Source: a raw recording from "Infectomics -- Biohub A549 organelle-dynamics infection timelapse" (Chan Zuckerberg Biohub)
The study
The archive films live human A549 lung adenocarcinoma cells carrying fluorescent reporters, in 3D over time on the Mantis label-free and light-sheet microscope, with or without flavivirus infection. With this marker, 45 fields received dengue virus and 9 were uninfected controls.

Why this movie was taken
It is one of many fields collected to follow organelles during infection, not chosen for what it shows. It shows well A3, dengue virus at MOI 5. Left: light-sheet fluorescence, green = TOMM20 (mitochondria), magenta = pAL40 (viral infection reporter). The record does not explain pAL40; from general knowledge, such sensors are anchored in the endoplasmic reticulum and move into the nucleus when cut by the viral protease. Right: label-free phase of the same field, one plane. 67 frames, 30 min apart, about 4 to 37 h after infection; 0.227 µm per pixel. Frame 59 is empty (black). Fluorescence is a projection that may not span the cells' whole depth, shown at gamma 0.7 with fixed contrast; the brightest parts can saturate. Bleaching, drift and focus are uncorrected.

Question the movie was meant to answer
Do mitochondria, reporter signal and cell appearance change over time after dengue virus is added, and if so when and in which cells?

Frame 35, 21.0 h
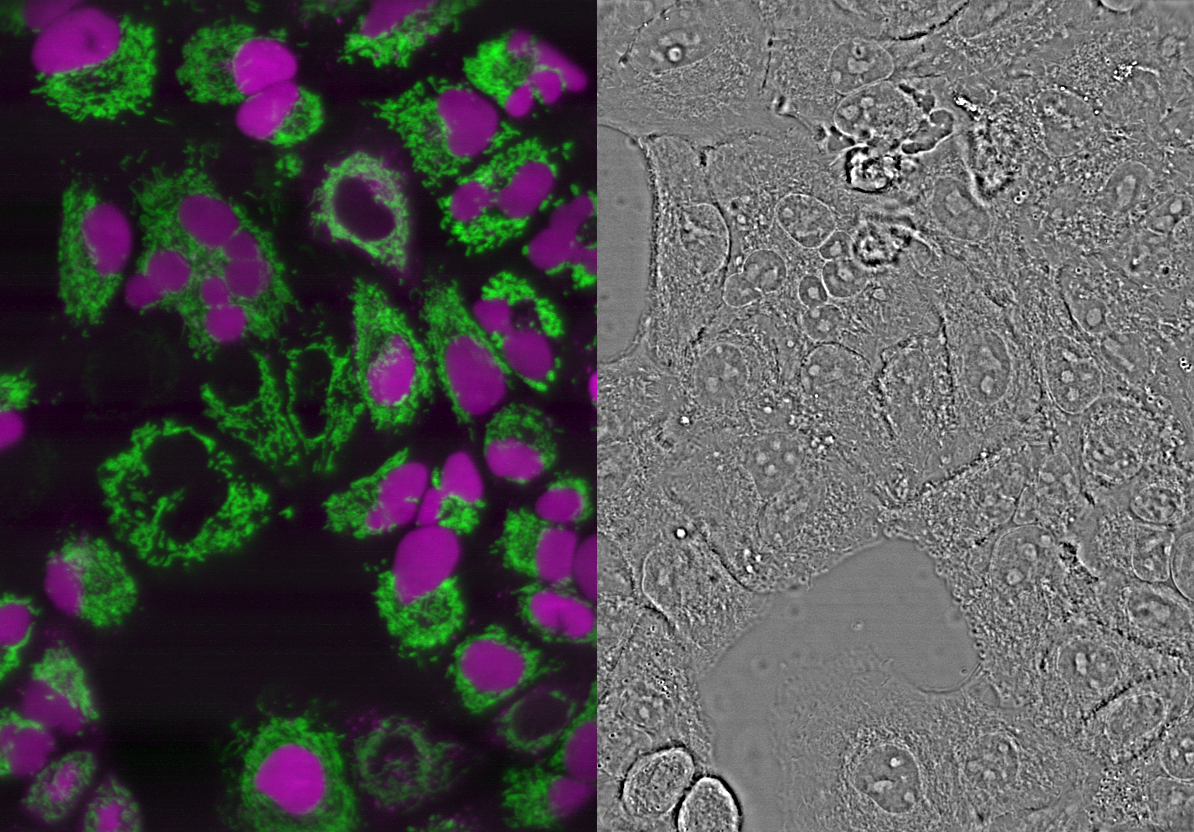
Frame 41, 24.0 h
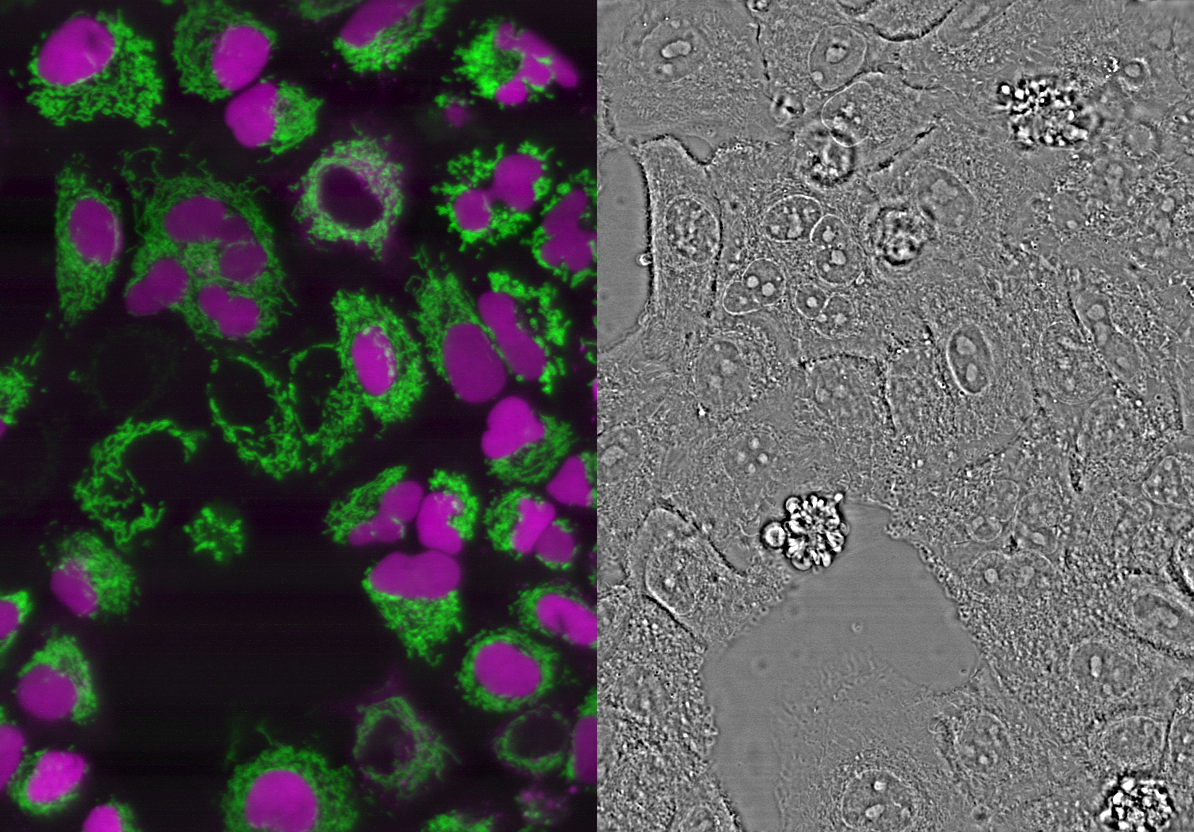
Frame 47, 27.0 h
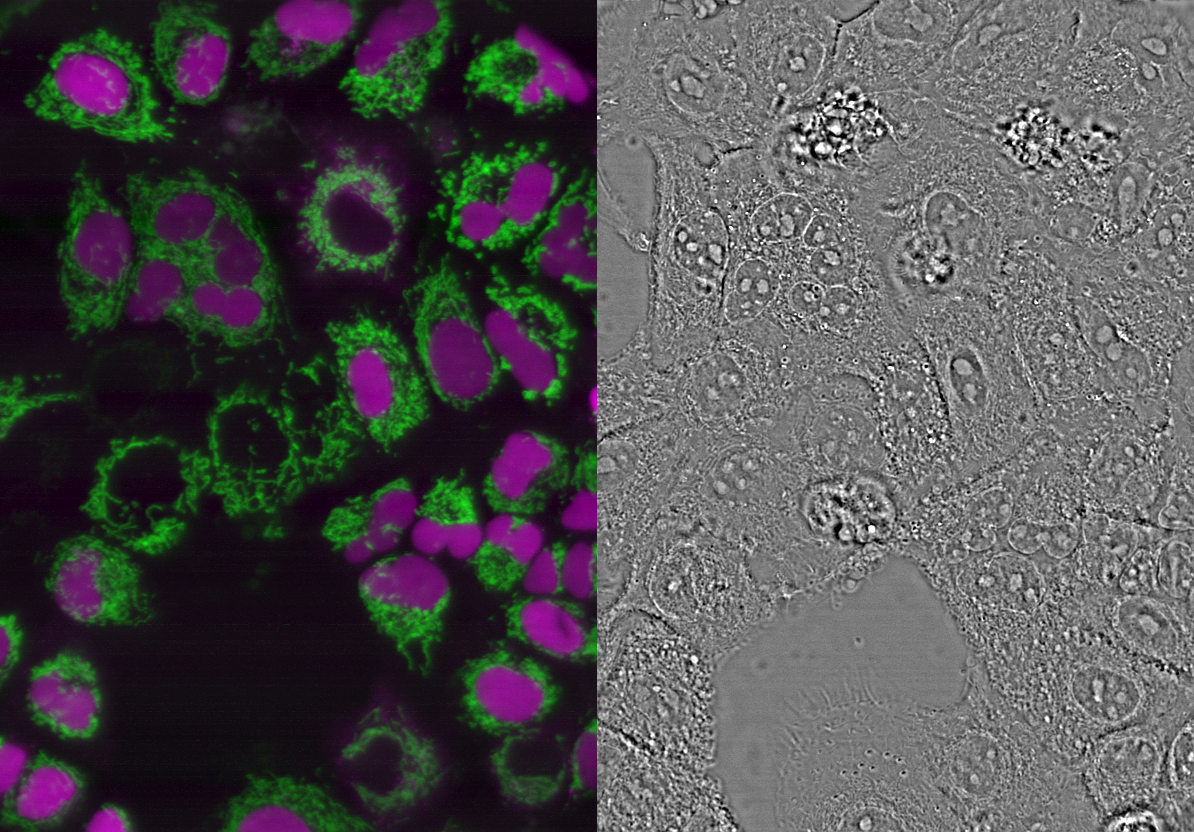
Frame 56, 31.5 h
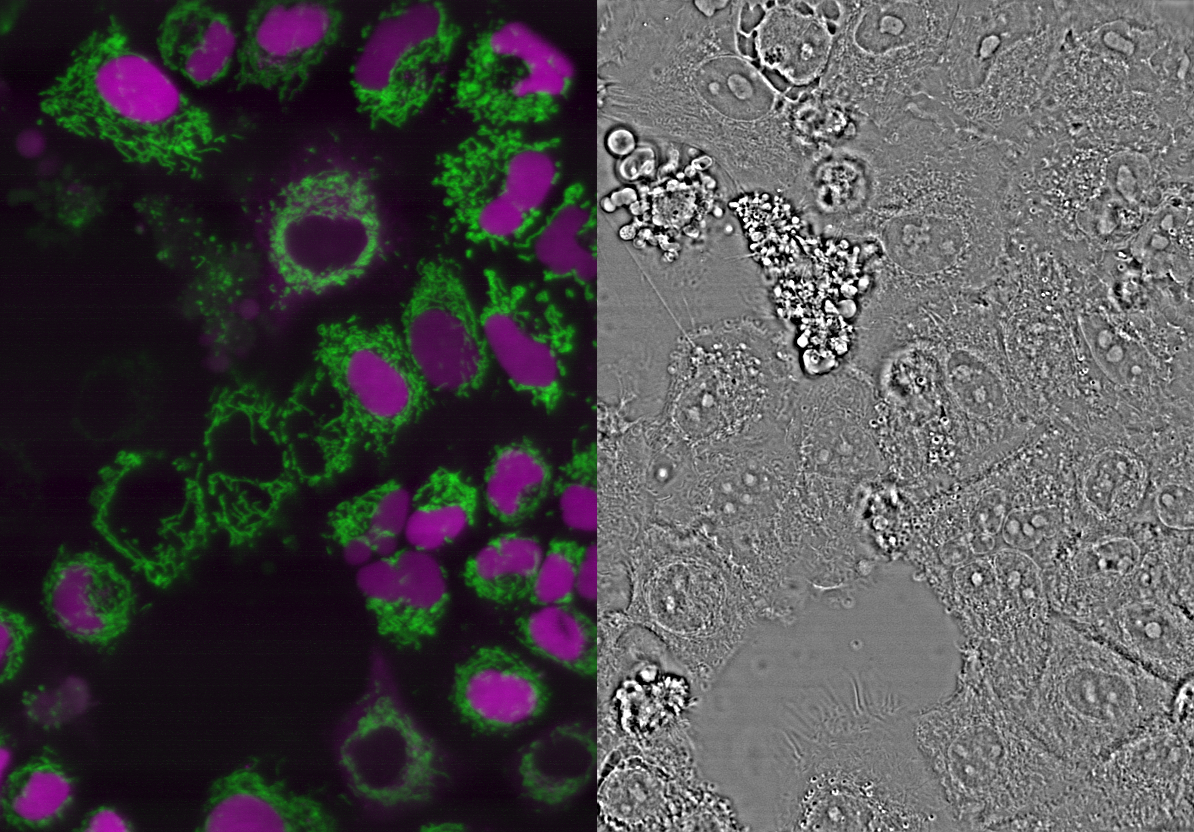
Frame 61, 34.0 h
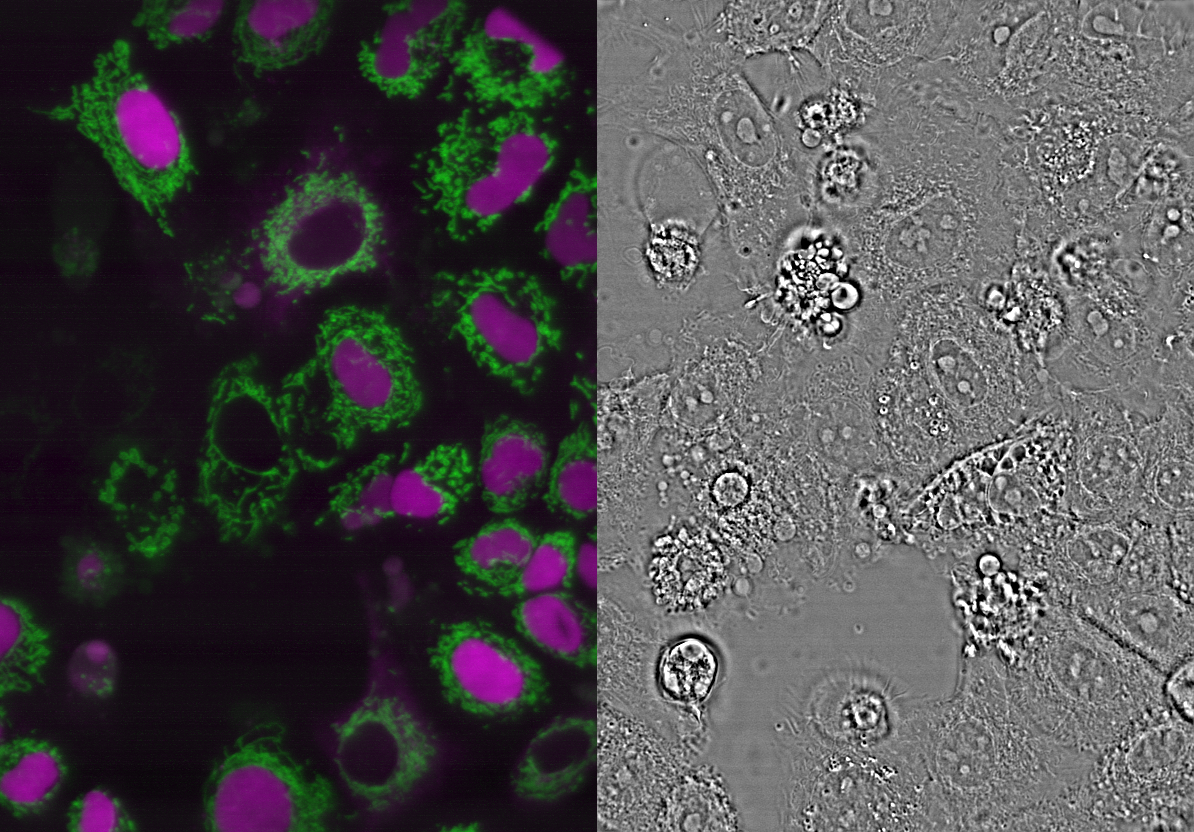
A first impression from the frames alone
Nuclear pAL40 fades slowly for hours before some switched cells collapse, while other nuclei stay bright or brighten. Seen: the nucleus of the cell beside the central survivor is bright from about 12 to 20 h, dimmer by 24 h and clearly dim from 27 to 31.5 h, and the cell then collapses at 32 h. The spindle-shaped cell and the multinucleate cell's neighbour also look dimmer after about 24 h than before, and both later collapse. At the same fixed contrast the upper-left and lower-right switched nuclei stay bright to 37 h, so uniform bleaching is a weak explanation. Inference: these cells may stop making sensor (translation shut-off), degrade it or lose nuclear retention through pore or envelope damage long before they bleb. The notes treat switching as lasting until an abrupt end and do not follow this fall. Limits: some cells that died early (lower right at 22.5 h) were still bright, so more than one death route is possible, and judging by eye from a projection is weak.

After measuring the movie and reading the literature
Dengue sensor fades before infected cells collapse
In dengue-infected lung cells, the glow of an infection sensor in the nucleus dimmed more in the four hours before death in 24 of 26 measured cells than in the typical neighbour that lived on, although many survivors dimmed too.

In this movie the infection sensor leaves the cytoplasm and fills the nuclei, mostly between about 8 and 16 h. The first reader proposed that some nuclei then fade for hours before their cell collapses. That is seen. The cell beside the central survivor drops from 366 units at 18.5 h to 140 at 30.5 h, keeps a smooth nucleus, and collapses at 32 h. The gap cell and the multinucleate cell's left neighbour lose about half or more before they die, while two other nuclei are at their brightest at 37 h.

What cannot be tested here comes first. Synthesis, degradation and nuclear thickness were not measured, and switch time was not tracked, so the cause stays open. Fading alone does not mean death either: 26 of 63 survivors end below 0.6 of their peak, one survivor in the main movie falls from 486 to 121, and fading in two of three fixed windows did not predict later death.

The narrower claim holds. Against survivors of the same movie at the same clock time, 24 of 26 dying cells lie below the survivor median over their last 4 h (x0.79 against x0.91), and 24 of 26 when the last 2 h are left out; 18 of 24 remain at a 6-h lead. Outside the reader's movie it is 16 of 18, clear in three movies and inconclusive in B4 (1 of 2). It also holds in 11 of 12 nuclei already bright at 13.5 h. As a predictor it is moderate (risk-set AUC 0.73).

Could the data reduction have made it? Nuclear area and mitochondrial signal do not differ from survivors, and integrated signal falls too, but only in 18 of 26, and not significantly at longer leads. The archive's projection has unknown depth, so a change of nuclear thickness or height remains possible.

Visible leakage is disfavoured: nuclei lose about 119 units while the surrounding ring also falls, rising in 2 of 25 cells. Falling resupply is the simplest inference, because dengue represses host translation progressively, also in A549 (PMC5225315). Level sensor signal in the one control after frame 17 fits this, but the control fell earlier and an unswitched cell in the main movie lost half its signal, so bleaching contributes and faster degradation is not excluded.

No paper accompanies the record. The nearest opened paper, PMC9640912, follows the same kind of sensor for 20 h and reports rising signal. New here is the late fade and its link with collapse in 28 deaths from five fields of 45; it is what known translation repression would predict. A dim nucleus late in infection need not mean weak infection.

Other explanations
1. Bleaching or lamp drift alone (10%): cannot make clock-matched neighbours differ or brighten, but probably contributes to the shared decline, as the fall of the unswitched survivor (142 to 73) suggests. Unequal synthesis between cells would be needed for the difference.

2. Nuclear thickness, height or focus within the projection (10%): area does not differ and integrated signal falls, but the integrated result is weaker than the concentration result, and depth is not available. Not excluded.

3. Leak from the nucleus (10%): no visible redistribution. Over 8 h nuclei lose a median of 119 units while the surrounding ring falls by 7.6 and rises in 2/25. Dengue does reduce Nup62, Nup98 and Nup153 (PMC7354628); a leak into a large, dim cytoplasm followed by sensor loss is not excluded.

4. Faster sensor degradation (20%): not separable from lost synthesis here.

5. Infection age (cuts across the above; open): early-infected cells may both fade and die earlier. Among nuclei at 200 units or more by f20 (13.5 h), dying cells still fade more (x0.80 vs x0.93, 11/12, p=0.0015), but switch time was not measured, and dying cells peaked earlier (18.5 vs 24.25 h, biased by truncation).

6. Mitosis mimicking dimming or death: occurs in switched cells. Recognised cases were not counted as deaths.

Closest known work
Nearest: PMC9640912 (opened, passages). Same kind of sensor (ER-anchored, NLS released by dengue protease), live U2OS cells, 20 h of imaging. It reports nuclear signal starting at about 8 h and continuing to increase. Left as new: the late fade and its association with later collapse, which I did not see in the passages read.
- PMC5225315 (opened, passages): dengue represses host translation progressively; single-cell puromycin in Huh7, polysomes in A549. Predicts a fade; fixed cells, no link to fate.
- PMC7600424 (opened, passages): enterovirus version of the sensor; nuclear signal, then dispersal at lysis; no slow earlier fade in the passages read.
- PMC7354628 (opened, passages): dengue and Zika protease alter nucleoporins; fixed cells; a possible route for leak.
- PMC8310316 (opened, passages): HSV-1 GFP and Hoechst decrease in plaque cores inside a wave ordered before membrane permeabilisation; plaque level, other virus.
- PMC8100109 (opened, passages): poliovirus GFP decay in single cells is treated as lysis.
- PMC2045667 (not opened, abstract opening): dengue causes UPR-linked translation attenuation in A549.

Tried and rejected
Measurements against the reading:
- Fixed-window prediction of later death: f34-f46 AUC 0.57, p=0.36; f38-f50 AUC 0.63, p=0.11. Only f44-f54 was significant (AUC 0.74, p=0.003), where 13/15 later deaths but also 29/66 survivors fell below x0.75.
- 26/63 survivors ended below 0.6 of their peak.
- Integrated signal at leads of 4 and 6 h: p=0.08 and 0.10.
- At a 6-h lead only 2/4 dying cells in B3 and 4/7 in B2 lay below survivors.
- Over 8 h, 4/25 dying cells did not fade more than the survivor median, including one that rose.
- Dying cells were also dimmer in level 2 h before collapse (mean percentile 0.28), so slope and level are not separated.
- Unswitched central survivor also lost half its signal.

Artefacts considered: clipping and dark light-sheet bands (row background varies by a few to about 10 units apart from deeper dark bands at f25) are far smaller than the fade.

Limits: deaths were called from galleries by one unblinded reader; some tracks are lobes or pieces of multinucleate cells; survivors at 37 h may be about to die. All five extra-movie slots were used (four infected, one control), so the other control fields were not checked.

